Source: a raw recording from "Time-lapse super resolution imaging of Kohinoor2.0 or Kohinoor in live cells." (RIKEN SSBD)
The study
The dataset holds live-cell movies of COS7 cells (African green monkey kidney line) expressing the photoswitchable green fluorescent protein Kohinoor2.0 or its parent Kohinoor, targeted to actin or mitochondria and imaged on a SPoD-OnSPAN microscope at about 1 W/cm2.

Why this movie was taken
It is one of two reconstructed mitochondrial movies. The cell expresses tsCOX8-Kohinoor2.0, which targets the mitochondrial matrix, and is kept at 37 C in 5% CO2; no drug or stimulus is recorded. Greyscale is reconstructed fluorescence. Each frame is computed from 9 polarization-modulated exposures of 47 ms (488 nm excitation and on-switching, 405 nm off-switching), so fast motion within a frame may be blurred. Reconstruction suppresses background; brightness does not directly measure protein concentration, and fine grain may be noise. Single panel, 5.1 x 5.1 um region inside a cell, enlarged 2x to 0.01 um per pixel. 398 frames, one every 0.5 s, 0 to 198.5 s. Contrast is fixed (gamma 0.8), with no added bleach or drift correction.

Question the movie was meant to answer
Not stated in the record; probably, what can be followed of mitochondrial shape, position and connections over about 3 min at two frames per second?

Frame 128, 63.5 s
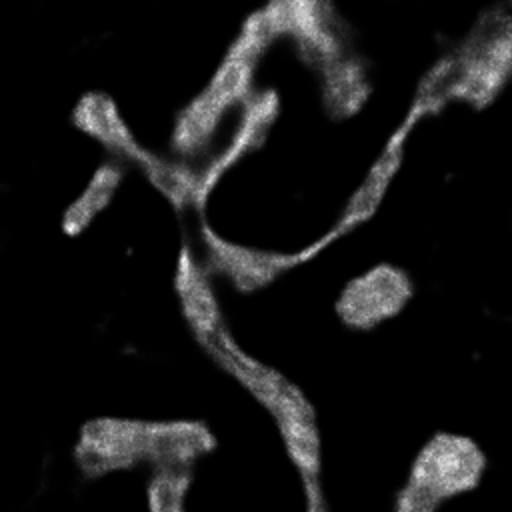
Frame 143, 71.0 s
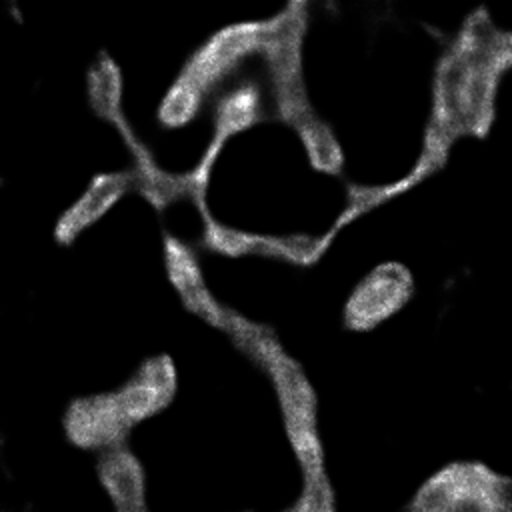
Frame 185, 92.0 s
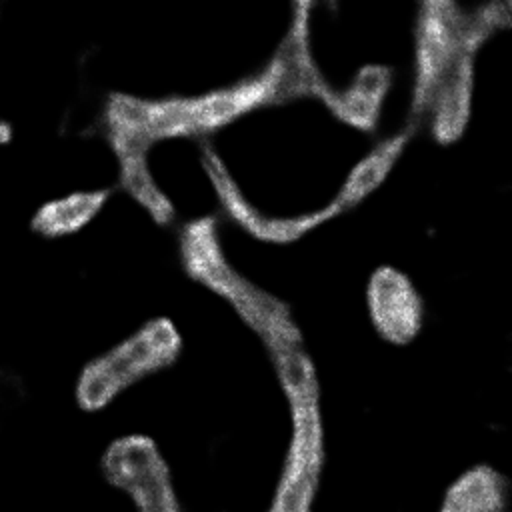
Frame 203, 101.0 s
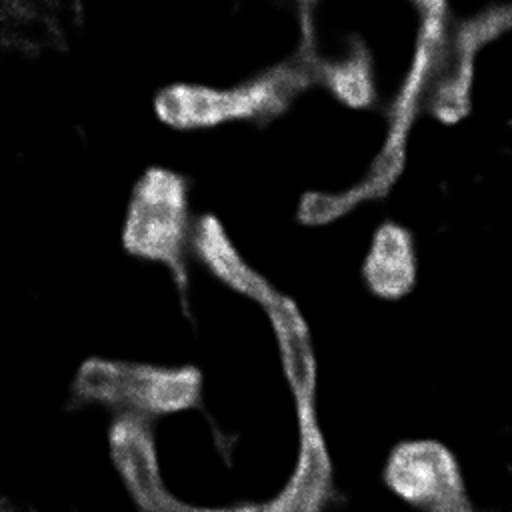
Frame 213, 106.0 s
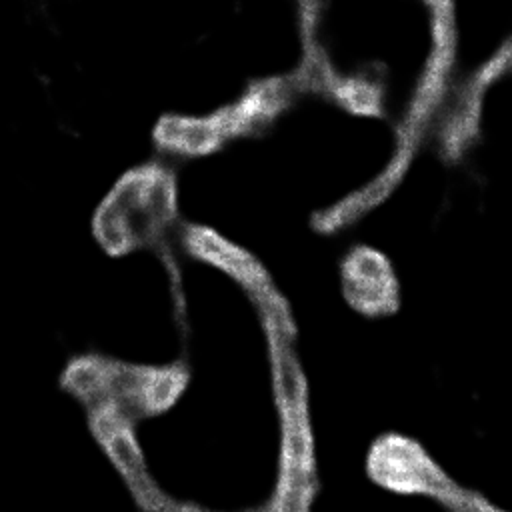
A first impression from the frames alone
A nearly stationary meeting point outlives the mitochondria that meet there. Seen: the partners change from left arm, branch, bridge and lower tubule (55.5-62 s), to left arm and lower tubule (77.5-90.5 s), to compact body and long tubule (94-153 s). The contact spot stays within about half a micrometre by eye, while nearby ends move 1 um or more. Inference: an unlabelled structure (ER junction, microtubule crossing, actin or a lysosome) may anchor contacts there. One tubule tip is a member for much of this time, so its own immobility is a simpler explanation.

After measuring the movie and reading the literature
Persistent mitochondrial meeting point moves like its neighbours
At one site in one cell, two mitochondrial ends kept parting and touching again in the same small area for about 100 seconds, but the spot wandered as much as a neighbouring contact and a free mitochondrion, so these data give no reason to suppose a hidden anchor.

Limits first: this is one site in one cell. No anchor is labelled, no known anchored contact was available as a positive control, and the bridge/branch period has only hand readings.

The first reader saw mitochondria come and go at a nearly fixed spot and suggested a hidden anchor. The spot exists: from 51 to 153 s contacts recur within 47 x 45 px, about half a micrometre, by hand reading. The bridge and branch leave at about 74-75 s.

But only 1 of 3 named partner changes is real. The lower and long tubule are one object. The left arm absorbs a small fragment and rounds into the 'compact body'; frame-to-frame overlap has a median of 0.88 in 62 steps. It merges briefly with the upper tubule, so its contents may mix. The same pair therefore meets throughout, with open gaps at 75-77.5 s and 83.5-87.5 s.

Nor is the spot unusually still. Over frames 207-307 its spread is 18.8 px, against 20.8 for a neighbouring contact, 18.8 for an isolated mitochondrion and 15.6 for the tubule tip; all intervals overlap. I then kept each end's path and shifted the partner in time. An anchor should make the real closest-approach point tighter than shifted ones. It did not: 18.8 px against 17.5, with 71% of 28 shifts as tight or tighter. Objects share little motion (correlations -0.10 to 0.24), so drift is not the explanation.

Contact follows the tip in x (slope 0.82, 90% 0.71-0.97), less certainly in y (0.04-0.73). Against my reading: that weak y relation, hand-read contacts tighter than the hand-read tip, and occupancy (0.46) above the grid 95th percentile (0.34), although another place in the field reaches 0.58. Fig4b has junctions up to 0.89, but I saw no partner exchange at a fixed spot there in 16 frames.

The simplest explanation is two slow neighbouring ends that keep meeting. That is inference; cause and mechanism are untested. Two-dimensional projection, averaging of nine exposures and background-suppressing reconstruction could produce some faint bridges or hide thin ones, so fusion, tethering and overlap cannot be told apart. They would not produce the large-scale recurrence. The 5.1 um crop limits the controls.

The source paper shows fusion and fission examples; the passages read do not mention a persistent site. The nearest paper opened, PMC9725753, already reports fission-fusion cycles at ER-defined hot spots, and PMC3359327 reports fission followed by fusion as common. Nothing new remains beyond one unlabelled, ordinary example.

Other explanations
(1) Lab-fixed unlabelled anchor (about 7%). For: recurrence within half a micrometre; hand-read contact tighter than tip; weak y slope; ER-defined hot spots in print. Against: controls equal; time-shift test gives no extra tightness; x follows tip. Co-label not available.
(2) Mitochondrion-borne node or tether moving with the end (about 13% as the main cause; also compatible with the best explanation). For: co-motion in x, re-contact after separation, published foci at tips and branch points. Against: the contact often lies along the tubule side; no label.
(3) Projection overlap or reconstruction haze as the main source of the apparent contacts (about 5%; probably present in some frames). For: median neck intensity 0.19-0.45 of the ends in later 10 s blocks; single matrix channel, no depth. Against: thin defined necks at frames 157-163 and dark gaps at other times.
(4) Registration or stage artefact: little common motion of objects; unlikely.

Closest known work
Nearest opened: PMC9725753 (passages): fission and fusion cycles occur at the same location or hot spots dictated by the ER, citing Abrisch 2020. Same: recurrent separation and contact in one place. Differs: ER and machinery labelled and perturbed there; none here, and our site shows no excess stability. Left as new: nothing beyond one unlabelled example.
PMC3359327 (opened, passages): fission followed by fusion has the highest frequency of sequential patterns (0.41 in HeLa). Same: parting and rejoining. Differs: 15 s sampling; positional stability not seen in the passages read.
PMC10052876 (opened, passages): SLC25A46 foci at tips, branch points and virtually all fission/fusion events. Differs: molecular marker.
PMC8350982 (opened): source; event examples only.
PMC8429648 (not opened, abstract): three-way ER-lysosome-mitochondrion contacts at division sites.
PMC7147108: id tried from memory for Abrisch 2020, not in the collection, unread.

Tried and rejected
Automatic weakest-link tracking before about frame 156 follows the bridge route; hand readings used there. First tip-contact r of 0.91-0.95 rejected as circular, tip redefined by watershed. First isolated-mitochondrion track lost 198 frames; replaced by keyframed centroid. Whole-frame registration is dominated by mitochondrial motion; replaced by displacement correlations. Time-shift test applied to frames 157-307 only; the bridge/branch period (103-150) has no such null. Its shifted partners overlap more (gap <=16 px in 38% against 9% of real frames), so it tests tightness of position, not contact frequency. No positive control for a truly anchored contact was available, so these nulls have unknown power.

